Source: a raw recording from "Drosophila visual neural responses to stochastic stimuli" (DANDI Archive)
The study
The authors alter ion channel expression in single cell types of the fly's motion-detection circuit and ask how the timing of excitatory and inhibitory inputs relates to the speed tuning of the direction-selective T4 (light edge) and T5 (dark edge) cells. T4 receives excitation from Mi1 and Tm3 and inhibition from Mi4 and the amacrine cell CT1.

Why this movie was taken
It is one of many recordings collected to measure responses of individual cell types during visual stimulation, and was not chosen for what it shows. This is a control female (Tm3_GC6f, no manipulation listed); other flies in the set overexpress the potassium channel slowpoke in Tm3. Tm3 neurons in the optic lobe of a living fly express GCaMP6f (brighter when calcium rises), imaged by two-photon at 930 nm. There is one grey fluorescence panel with no labels. Each frame averages 4 raw frames, about 0.31 s apart, for 59.69 s, taking the stated 13 Hz as correct (the series header says 3 Hz). The clip is an excerpt (raw frames 6005-6784 of 10105). The stimulus during it is not stored. Stored frames appear motion-corrected, which can leave black margins and jumps; stripes or uniform flicker are probably stray stimulus light. Contrast is fixed, smoothing is 1 px, and scale and orientation are not recorded.

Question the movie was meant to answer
Does calcium in control Tm3 neurons change during a visual-stimulus session, and if so where and with what time course?

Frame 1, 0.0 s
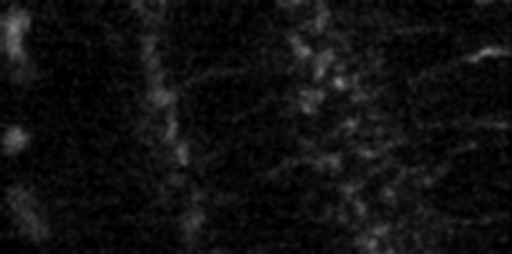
The neurons here are Tm3 cells, columnar relays of the fly's motion pathway. From other work, Tm3 has dendrites in medulla layers M1 and M5 and an output arbor in M9/10, and a brightness increase reduces the glutamate that lamina L1 cells release onto it; glutamate-gated and GABA-gated chloride channels together make the ON response (PMC6845231). Tm3 then depolarizes, calcium enters, and its terminals release acetylcholine onto T4 dendrites in layer 10. T4 compares this excitation with differently timed inhibition from Mi4 and CT1 to extract direction. Overexpressing slowpoke, a calcium-activated potassium channel, should alter Tm3's timing, so this unmanipulated control supplies the normal response.

GCaMP6f outlines a narrow arbor band, a broad zone of varicosities, thin columnar neurites between them, and others leaving the broad zone on its far side. The rounded patches at the edge beyond the narrow band are probably Tm3 cell bodies, which lie outside the medulla's distal surface. On that orientation the band would be the outermost arbor, perhaps M1, the broad zone perhaps M5, and the outgoing neurites would head for M9/10; these layer names are a guess.

At this moment the signal is low and uneven, with no layer uniformly lit. That could be rest, but brighter spots may simply hold more indicator or membrane in focus; only change over time can reveal calcium activity.

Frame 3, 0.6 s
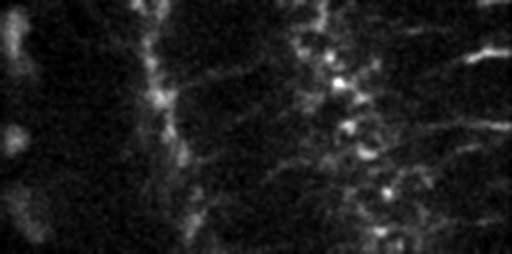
Tm3 neurons take up calcium together across both arbor bands. The narrow band and the main broad-zone boutons roughly double in brightness by 0.6 s, with more than half of the band's gain already made at 0.3 s, and the neurites leaving the broad zone brighten as well. The probable cell bodies at the edge gain only about a third, so a uniform increase in illumination cannot explain the rise; a smaller somatic signal is expected if most calcium channels lie on the arbors.

A synchronous rise across neighbouring columns would fit a wide brightness increase that relieves L1's inhibition, letting depolarization open voltage-gated calcium channels along the cell. The stimulus is unknown, so this link is a guess. The varicosities become the brightest points, perhaps because calcium channels cluster there or because they hold more indicator.

Almost no labelled structure loses brightness, so the change does not look like one focal plane being exchanged for another. Compact boutons gain most and the fainter processes beside them gain less, so the arbor's outline sharpens as calcium enters.

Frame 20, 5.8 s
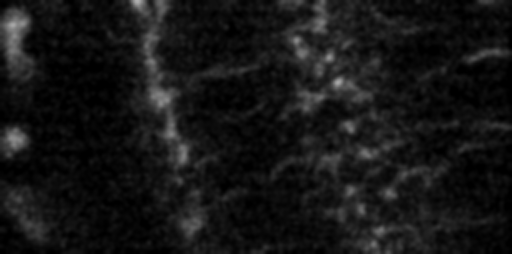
Tm3 calcium fluctuates and then falls in both arbor layers. After a high point near 2.5–2.8 s, the narrow band loses about half its brightness by 3.4 s and the broad-zone boutons about a quarter or more, and both recover by 4.6 s with the same outlines. In other neurons GCaMP6f signals decay within several tenths of a second, so a brief lapse in drive, with pumps clearing calcium before entry resumes, fits this dip.

The larger loss begins at 5.5 s, when the broad-zone boutons and outgoing neurites dim while the narrow band is still bright; the band follows by 5.8 s. Calcium may therefore leave the boutons slightly sooner, though the lead is a single frame.

The round boutons sink to nearly the brightness of the diffuse patches and elongated processes beside them, which also dim but much less. Those steadier processes then stand out only by comparison. The probable cell bodies decline slightly. This fits calcium extrusion from the most responsive parts of the arbor better than movement to another depth, although a small shift cannot be excluded.

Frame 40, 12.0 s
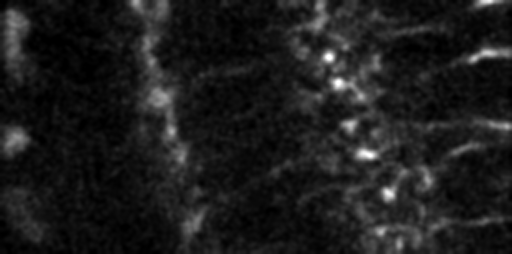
Tm3 calcium stays low and then rises in two steps, earlier in the broad zone than in the narrow band. From 5.8 to 8.9 s the band, the varicosities and the outgoing neurites fade with nearly the same outlines, as expected when calcium is pumped out and little enters. The probable cell bodies fade too, by roughly a fifth and more slowly, which suggests slower clearance in the larger somatic volume.

At 10.5 s the broad-zone boutons and outgoing neurites brighten by more than half and hold that level. The narrow band jumps with them but sags again by 11.4 s, and only at 11.7–12.0 s do the band and the boutons climb together. Depolarization probably resumes at about 10.5 s, with entry sustained in the boutons but not at first in the band; local channel density or inhibition could cause that difference.

The faint processes beside the boutons hardly change, so a bouton rising among them accounts for its sharper outline without a return in depth. A rise over 1.5 s is slow for one brief GCaMP6f transient, so sustained or repeated drive is likely. The stimulus remains unknown.

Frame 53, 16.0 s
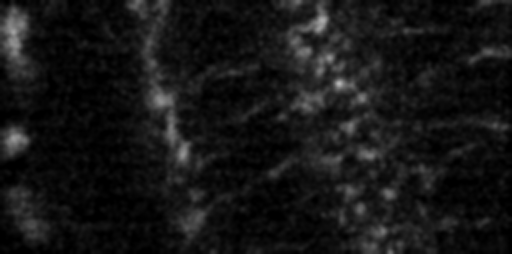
Tm3 neurons go through a coordinated rise, dip, rise and fall of calcium. The narrow band, broad-zone varicosities and many neurites peak at 12.3 s, dim by 13.2 s, climb to a higher peak near 15 s and drop by about a third at 15.4 s. The main boutons keep their places and outlines throughout, and the probable cell bodies follow with a much smaller swing, so neither refocusing nor a general change in illumination explains it well. Shared visual drive across neighbouring columns, letting calcium in and then lapsing as pumps clear it, would fit, but the stimulus is unknown.

The fall continues to 16.0 s. Boutons and outgoing neurites lose roughly half of their peak brightness, while the diffuse patches and an elongated process beside them lose less and so look clearer. The probable cell bodies hold near the level they reached at the peak instead of brightening, as expected of a compartment that clears calcium slowly. The loss resembles the fall near 5.8 s, and the same arbor parts lead it both times, which supports a recurring lapse in drive.

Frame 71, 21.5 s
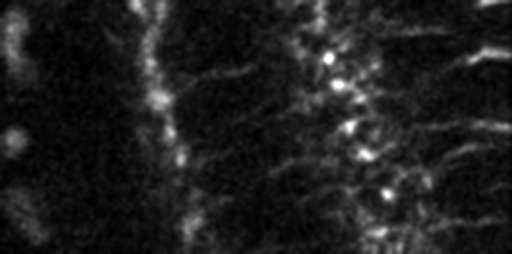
Tm3 calcium stays low for several seconds and then rises in both arbor layers, with the broad zone gaining first. From 16.0 to 19.7 s the narrow band, broad-zone patches and outgoing neurites dim. A partial recovery at 17.5–18.2 s, clearest in the band and one outgoing neurite, lasts about three frames and could be a small bout of calcium entry.

At 20.6 s the upper broad-zone bouton more than doubles within one frame, and its neighbours brighten in place, while the narrow band gains about two thirds. The faint processes beside the boutons barely change, so the boutons stand out because they brighten, with no need for refocusing. After a small sag at 21.2 s, both layers and the outgoing neurites rise again at 21.5 s, when the band makes its largest gain. Calcium entry along depolarized Tm3 cells in several columns, perhaps under shared visual drive, fits this sequence.

The probable cell bodies also brighten, by about a fifth to two fifths, mostly at 21.5 s. The sequence resembles 5.8–12.0 s, including the earlier and firmer rise in the broad zone, but two cycles cannot yet establish a stimulus rhythm.

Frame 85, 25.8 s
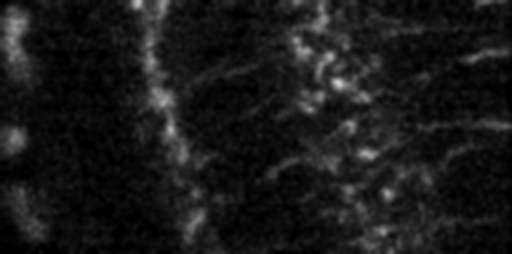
Tm3 calcium dips and recovers twice within this high phase, then begins to fall. The narrow band and broad-zone varicosities stay bright until 22.5 s and dim by 23.1 s. The boutons are back to their former level at 23.4 s, while the band stays low through 23.7 s and recovers by 24.0–24.3 s. Main boutons keep their places and outlines, and the probable cell bodies change far less, so weakening drive with calcium clearance and then renewed entry fits better than a change in illumination. The quicker return in the boutons suggests that the two arbors do not share one time course.

By 25.8 s the boutons and outgoing neurites have lost about a third of their brightness and the band about a quarter. An elongated process beside the dimming upper bouton is no brighter than it was at 22.5 s, so it is uncovered by contrast and not brought into focus. The patches around it hold or gain slightly with the last fluctuation. Calcium is therefore probably falling in the most responsive boutons first.

Falls at 5.8, 16.0 and 25.8 s are about 10 s apart, which suggests a repeating drive; an internal rhythm would look the same here.

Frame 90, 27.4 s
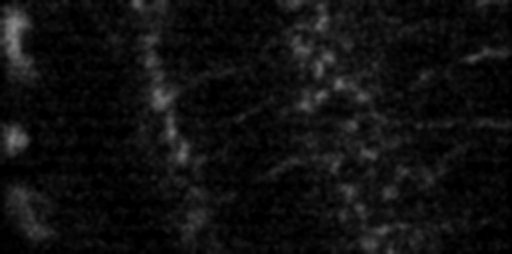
Tm3 calcium falls quickly in both arbor layers and then stays low. The narrow band, the broad-zone varicosities and several outgoing neurites lose most of their remaining brightness between 25.8 and 26.5 s, then change little. The boutons keep their places as they dim, and no labelled structure gains lasting brightness in exchange, so a loss of focus explains the drop poorly. The probable cell bodies decline only by about a tenth to a fifth, and more gradually, which argues against a loss of illumination and suggests slower somatic clearance. A drop completed in about 0.7 s fits what is known of GCaMP6f decay once calcium entry stops and pumps clear the ion, perhaps because Tm3's excitatory drive lapsed. The stimulus remains unknown.

The middle of the narrow band recovers slightly by 27.1 s while the varicosities stay dim, but this is no larger than the frame-to-frame flicker and does not show separate layer responses. Boutons, which were several times brighter than the neighbouring processes, are now close to their level, so the arbor looks more uniform at rest than when it is active.

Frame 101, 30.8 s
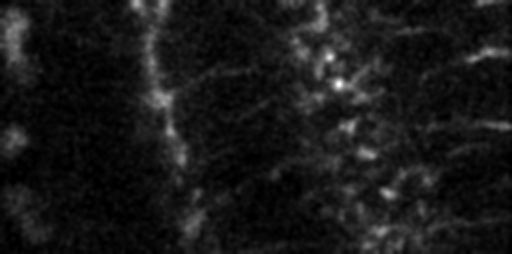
Tm3 calcium stays low for about three seconds and then rises abruptly in both arbor layers. The narrow band fades slowly until 30.2 s and the broad-zone boutons stay dim. Within one frame, at 30.5 s, the boutons and outgoing neurites brighten by half or more and the band nearly doubles, and all gain again by 30.8 s. Shared depolarization opening calcium channels across columns would fit a rise within 0.6 s.

The probable cell bodies gain much less, up to about a fifth, so extra illumination cannot account for the rise, but they do take part in it. The gain is uneven along the arbor: boutons more than double, while the diffuse patches and the elongated process next to them rise by about a third. A side branch becomes visible beside one bouton as it fills. Stronger calcium entry at the boutons explains this pattern without a change of depth, because nothing fades as they appear.

Similar rises began around 10 and 20 s, and the opposite falls came at 5.8, 16.0 and 25.8 s. An alternation this regular, roughly every 5 s, makes a repeating stimulus plausible, though an internal rhythm remains possible.

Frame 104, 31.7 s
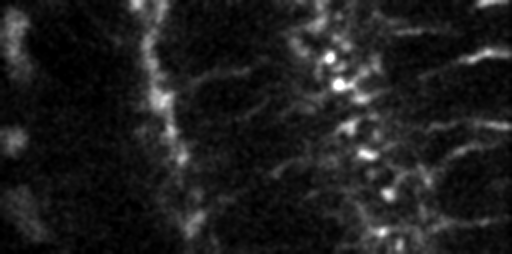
Tm3 neurons keep taking in calcium, extending the rise that began at 30.5 s to more than a second. Most of the boutons' gain comes by 31.1 s, in fixed positions, after which they hold near their peak. The narrow band and the outgoing neurites climb more gradually and are still gaining at 31.7 s. The probable cell bodies stay nearly steady, so a general increase in light is unlikely. Calcium staying high suggests that entry continues to match or exceed clearance, as sustained or repeated depolarization would allow. The brightest bouton is near the display limit, so its apparent plateau may hide a further rise.

The diffuse patches and the elongated process beside the boutons keep the same brightness while the boutons gain, and a forked branch from one bouton fills in. The active arbor is thus becoming more contrasted because its boutons load with calcium. Boutons leading and the band catching up also occurred near 10.5–12 and 20.6–21.5 s. This third repeat strengthens the recurrence, and it hints that the broad zone responds faster or more strongly at onset than the narrow band.

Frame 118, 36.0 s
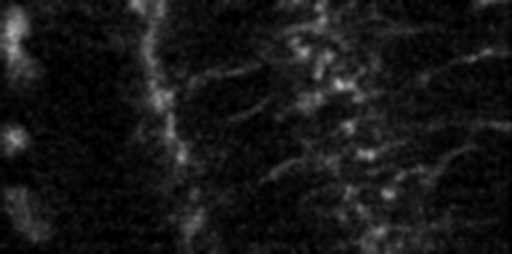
Tm3 neurons hold calcium high for nearly four seconds, with one clear dip, and then lose most of it. Both layers climb to 32.9 s, fall by 33.5 s, when the narrow band loses more than a quarter of its brightness, and recover to a higher level at 34.2 s; boutons keep their places. GCaMP6f from a single brief rise would have faded, so calcium entry is probably renewed under repeated depolarization, or sustained with a short lapse. Near-saturated boutons could hide part of their swing.

The probable cell bodies brighten slowly across this phase, the largest by about two fifths, and peak at 35.4 s. This ramp suggests that somatic calcium accumulates during sustained drive and follows the arbors with a delay.

From 35.4 to 36.0 s the boutons, narrow band and outgoing neurites lose about half of their brightness. One round bouton sinks to the level of the elongated process beside it, which dims less, and the cell bodies begin a slow decline. Calcium extrusion after drive lapses explains this without refocusing.

Falls at 5.8, 16.0, 25.8 and 36.0 s recur about every 10 s. Such regularity suggests a timed trigger, most simply a repeating stimulus.

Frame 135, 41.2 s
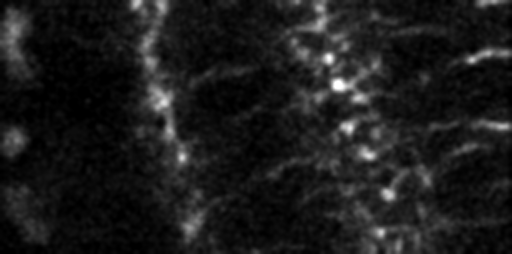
Tm3 calcium stays low for about four seconds, then rises in both arbor layers. The narrow band and broad-zone boutons dim further by 37.2 s and stay faint through 40.3 s, with fluctuations no larger than flicker. Their outlines hold through this phase, so calcium extrusion outpacing entry is a reasonable reading. The probable cell bodies decline slowly over the same seconds and reach their lowest level only near 40 s, as slower somatic clearance would produce.

At 40.6 s the band and boutons brighten by about half in one frame, and by 41.2 s the band has doubled and the central bouton has gained almost threefold, together with the outgoing neurites. The cell bodies rise only slightly, so extra illumination is unlikely. The elongated process beside the upper bouton brightens a little too while that bouton overtakes it, so the bouton's compact outline appears through its own calcium gain. Shared depolarization across columns fits this rise.

This fourth rise, after those near 10.5, 20.6 and 30.5 s, supports a cycle of about 10 s with roughly equal high and low phases. A repeating stimulus acting through Tm3's visual input now seems the likeliest cause.

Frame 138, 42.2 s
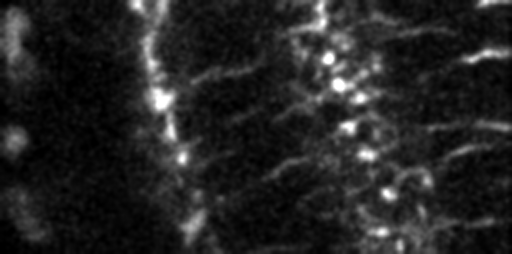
Tm3 neurons keep taking in calcium, most visibly in the narrow arbor band. The band's central swelling, the strand below it and the small bouton at its end brighten from 41.2 s in fixed positions; the end bouton levels off at 41.8 s, while the swelling is still gaining at 42.2 s, where part of it reaches the display limit. A climb of about half in one second fits continuing depolarization, with calcium entry exceeding extrusion.

The broad-zone boutons gain less, but the brightest are near the display limit, so this does not show a weaker response there. They had already made most of their rise by 41.2 s, and near 31 s too the boutons rose ahead of the band. The repeated order suggests that the band loads more slowly.

The neurites between the layers brighten by about half and a short side branch appears beside the band's end bouton, so calcium also rises in the processes linking the arbors, where membrane is sparse and the signal faint. The probable cell bodies gain about a fifth. Their parallel rise is too small to mean that illumination has increased by the amount seen in the arbors.

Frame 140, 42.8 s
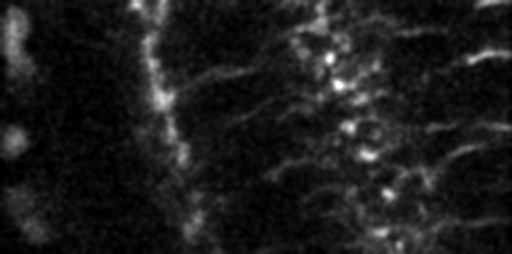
Tm3 calcium falls partway in both arbor layers about two seconds after this rise began. The narrow band loses nearly a third of its brightness by 42.5 s, when its central swelling, the strand below and the end bouton all dim in place, and it then holds. The broad-zone boutons fall over two frames, the central one by about a quarter by 42.8 s. The probable cell bodies hold or brighten slightly, so lost illumination is unlikely. A step within 0.3 s fits lapsing drive, with pumps clearing calcium as channels close.

The level reached is still about twice that of the preceding low phase, so calcium entry has probably weakened and not stopped. A second, smaller input may persist, or the lapse may be too short for full clearance. The main boutons stay recognizable in the same places throughout.

Similar partial dips came about three seconds into the earlier high phases, near 3.4, 13.2, 23.1 and 33.5 s. Here it comes slightly sooner after the rise. The recurrence suggests that activity within each high phase is itself structured, perhaps by changes in what the fly sees, though the stimulus is unknown.

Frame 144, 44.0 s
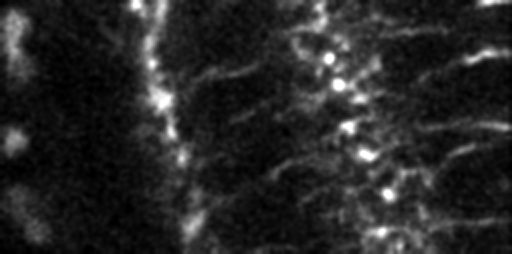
Tm3 calcium rises again in both arbor layers after a dip lasting about a second. The narrow band is dimmest near 43.1 s and the upper broad-zone bouton near 42.5 s. The boutons, the band's central swelling and several outgoing neurites then brighten through 44.0 s, with the largest step at 43.7 s. The main boutons stay in place and keep their outlines, while the probable cell bodies gain only about a sixth, so renewed calcium entry fits better than added light or a change of depth. A climb spread over about 0.9 s suggests sustained or repeated depolarization, perhaps from shared visual drive, more than one brief transient.

Fine branches beside the boutons and the faint processes around them brighten with the arbor, so no part of it fades as others rise. The brightest boutons and part of the band's swelling approach the display limit, so their late gain may be underestimated.

The dip was thus an interruption within the high phase. Calcium entry resumes before the arbors return to rest, which supports faster fluctuations riding on the roughly 10 s cycle.

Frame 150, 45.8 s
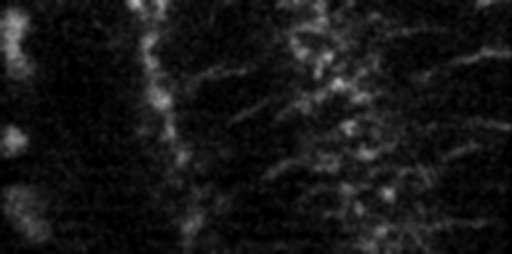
Tm3 calcium peaks near 44.3 s, ebbs over about a second and then drops. Between 44.3 and 45.5 s the narrow band's central swelling, its lower boutons and many broad-zone boutons dim gradually in fixed positions, while the probable cell bodies peak at about 44.6 s and stay steadier, so fading illumination is unlikely. This is slower than the drop near 26 s, suggesting that calcium entry wanes at first and does not simply stop. The brightest boutons appear to resist the decline, but they sit near the display limit, which could hide it.

At 45.8 s the boutons, band and outgoing neurites lose another third or more in a single frame. The uppermost round bouton falls by almost half, towards the level of the elongated process beside it, which falls only by about a fifth and so becomes easier to see. The cell bodies dim slightly. A second, faster loss in every part of the arbor fits drive ending and calcium being pumped out, without a change of depth.

This fifth fall keeps the roughly 10 s spacing, strengthening the case for a timed trigger. The late somatic peak again suggests that calcium builds up and clears more slowly in the cell bodies.

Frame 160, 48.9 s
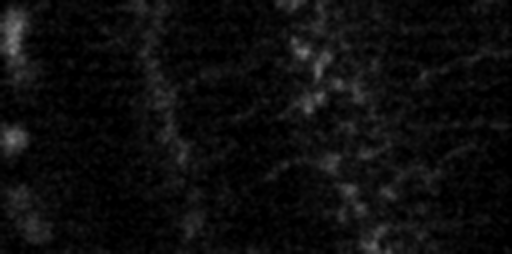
Tm3 calcium declines into another low phase, with entry falling below extrusion in both arbor layers. The narrow band loses about a third of its brightness by 46.5 s and keeps roughly the same outline, while the upper broad-zone bouton and outgoing neurites fade more gradually. An early step followed by a slow loss could mean that drive lapses first and residual calcium is then cleared. A brief gain in the band's lower boutons at 48.3 s is no larger than flicker.

By 48.9 s the band and boutons are at their faintest, while several broad-zone patches and an elongated process keep much of their brightness. These steadier parts probably hold indicator with little calcium change, so they set the appearance of the resting arbor.

The probable cell bodies also dim, by about a quarter to a third, and do so steadily over the three seconds. The arbors lose most of theirs in the first second. Slow somatic clearance would explain both the size and the timing, and makes a loss of illumination unnecessary. This matches the earlier low phases.

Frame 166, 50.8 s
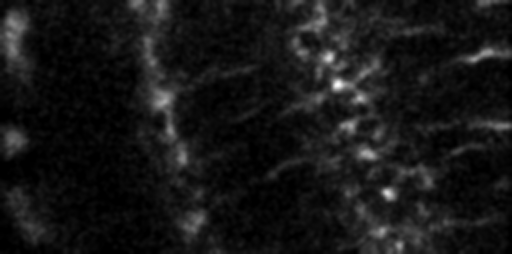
Tm3 calcium rises again in both arbor layers, ending this low phase. After small fluctuations until 49.8 s, the narrow band's lower bouton brightens by 50.2 s. The whole band, many broad-zone boutons and the outgoing neurites then climb steeply through 50.8 s. The probable cell bodies gain only slightly, so added illumination is unlikely. The central broad-zone bouton doubles without moving, and the band's swelling and strand gain in place, which fits calcium entry during shared depolarization over about 0.6 s. The lower bouton's lead is no larger than flicker and does not show that one layer responds first.

Above the central bouton, the round upper bouton overtakes the elongated process beside it, which does not dim, and a side branch fills in nearby. The reversal of the pattern seen at 45.8 s thus comes from calcium returning to the same boutons.

This fifth rise keeps the roughly 10 s spacing. Such regularity favours a repeating stimulus acting through Tm3's visual input, although without a stimulus record an internal rhythm or evoked movement cannot be ruled out.

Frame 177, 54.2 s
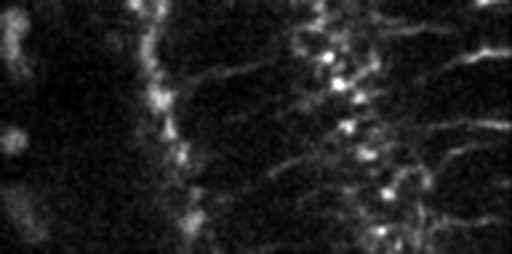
Tm3 calcium dips and recovers twice within this high phase, in both arbor layers. The narrow band's swelling and strand, and most broad-zone boutons, dim by 51.4 s, brighten to a peak near 52.3 s, fade to about 53.5 s and brighten strongly by 54.2 s. The boutons keep their places and outlines, so a depth shift explains this poorly. The probable cell bodies follow the same swings at less than half the relative size, so changing illumination is also unlikely. Intermittent depolarization, with calcium entering in bouts and being cleared between them, fits best.

The dips lie about 2 s apart, and so do the recoveries, much like the peaks near 42.2 and 44.3 s. The boutons lose less at 51.4 s than the band does, and the two layers otherwise rise and fall together. This strengthens the case for faster calcium fluctuations within the 10 s cycle, perhaps driven by repeated light changes, though the stimulus is unknown. Between the dips calcium never returns to the resting level, so either drive persists at a lower level or each lapse is too short for full clearance.

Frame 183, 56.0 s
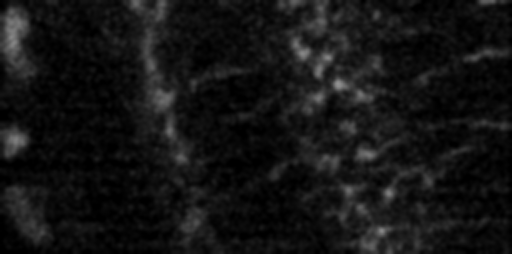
Tm3 calcium peaks near 54.5 s and falls in two steps. The narrow band and broad-zone boutons brighten further to 54.5 s, stay fairly bright at 54.8 s and dim by 55.1 s. Most boutons keep their places and the probable cell bodies decline only slightly, so calcium extrusion outpacing entry as drive lapses fits better than lost light. The band then recovers slightly by 55.4 s, but no more than flicker would allow.

Between 55.7 and 56.0 s both layers and the outgoing neurites lose about another third within one frame. The uppermost round bouton sinks to the level of the elongated process beside it, which brightens briefly at 55.7 s and then fades too, and diffuse patches nearby stay visible because they change least. The same boutons lose their signal in each fall, as expected if they carry the strongest calcium entry.

This sixth fall keeps the roughly 10 s spacing. The preceding peak also falls about 10 s after that at 44.3 s, suggesting that the faster fluctuations may be locked to the cycle. A repeating stimulus would explain this.

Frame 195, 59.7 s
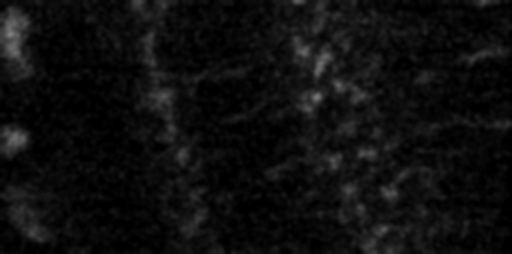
Tm3 calcium settles into a sixth low phase, with extrusion outpacing weakened entry in both arbor layers. Most of the fall was complete by 56.0 s; the narrow band, broad-zone boutons and outgoing neurites lose another quarter or so by 56.6 s and stay faint through 57.8 s. The main boutons keep their places. The probable cell bodies decline more slowly, by about a quarter by 58.2 s, so calcium clearance fits better than lost illumination. The layers recover weakly around 58.5–59.1 s and dim again by 59.7 s. This could be a small bout of entry, but it is little larger than flicker.

The clip ends before the next rise would be due, between 60 and 61 s. Over the minute, Tm3 calcium rose and fell across both arbor layers and, weakly and later, in the probable cell bodies, in roughly 10 s cycles carrying faster fluctuations. The same boutons brighten and dim in fixed places each time while the processes beside them stay steadier, so calcium accounts for the cycle better than movement in depth does. Its cause is probably a repeating visual stimulus, which the clip itself does not record.

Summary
Tm3 neurons carry brightness-increase signals through the medulla. From other work, relief from L1 inhibition depolarizes them, calcium enters, and acetylcholine release excites T4. Here calcium rose and fell together across two arbor layers and the neurites between and beyond them. Both layers were faint at 0 s, bright by 21.5 s, and faint again at 59.7 s. Brightness began to climb near 10.5, 20.6, 30.5, 40.6 and 50.5 s and fell near 5.8, 15.7, 26, 36, 45.8 and 56 s, a cycle of about 10 s with high and low phases of about 5 s each. The narrow band and the main boutons were about two and a half times brighter in high phases. Within high phases, boutons fixed in place dimmed and recovered within a second or two (peaks near 12.3, 15, 42.2, 44.3, 52.3 and 54.5 s), as expected if depolarization lets calcium in and pumps then clear it. Boutons sank to the level of steadier neighbouring processes in each low phase, which changed the arbor's look without any structure becoming brighter. The edge patches, probably Tm3 cell bodies, followed with a swing of only about a fifth and a delay of about half a second.

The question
Yes, with high confidence: Tm3 calcium changes, strongly in the narrow band, the broad-zone boutons and their neurites, and weakly in the probable cell bodies. The first steep rise takes about 0.3 to 0.6 s and the full climb 1 to 2 s; falls take about 0.6 to 1 s. Movement in depth is an unlikely cause, because nothing labelled is brighter in the low phases, though a small shift cannot be excluded. Four other control recordings, three of them from other flies, show the same cycle of about 10 s, so the session's stimulus schedule is the likeliest driver. With no stimulus record, I cannot assign a latency or say which light change evokes the rise.

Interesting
1. The 10 s cycle is shared across flies. An internal rhythm or spontaneous movement would hardly keep the same period in different animals, so timed stimulation is the best explanation. In a region without labelled cells, faint background light flickers above and below its low-phase level during high phases and is steady in low phases, which may be stray light from a changing stimulus. My confidence is high for the shared cycle, moderate for visual drive. Aligning the cycle to the logged stimulus, and imaging in darkness, would test it.

2. The two arbors are not always in step. In the rises near 10.5 and 20.6 s the broad-zone boutons climbed first and held while the narrow band sagged and caught up about a second later. Layer-specific inhibition or channel density could do this. My confidence is low to moderate, since later rises were closer together. Averaging many cycles per layer at a faster frame rate would decide.

3. The probable cell bodies ramp up slowly through a high phase (clearest at 31–35 s) and decay slowly afterwards. Similar round bodies beyond the narrow band also lag in two other flies. This could reflect weak calcium entry and slow clearance in the soma. Sparse labelling, to link a body with its own arbor, would confirm it.

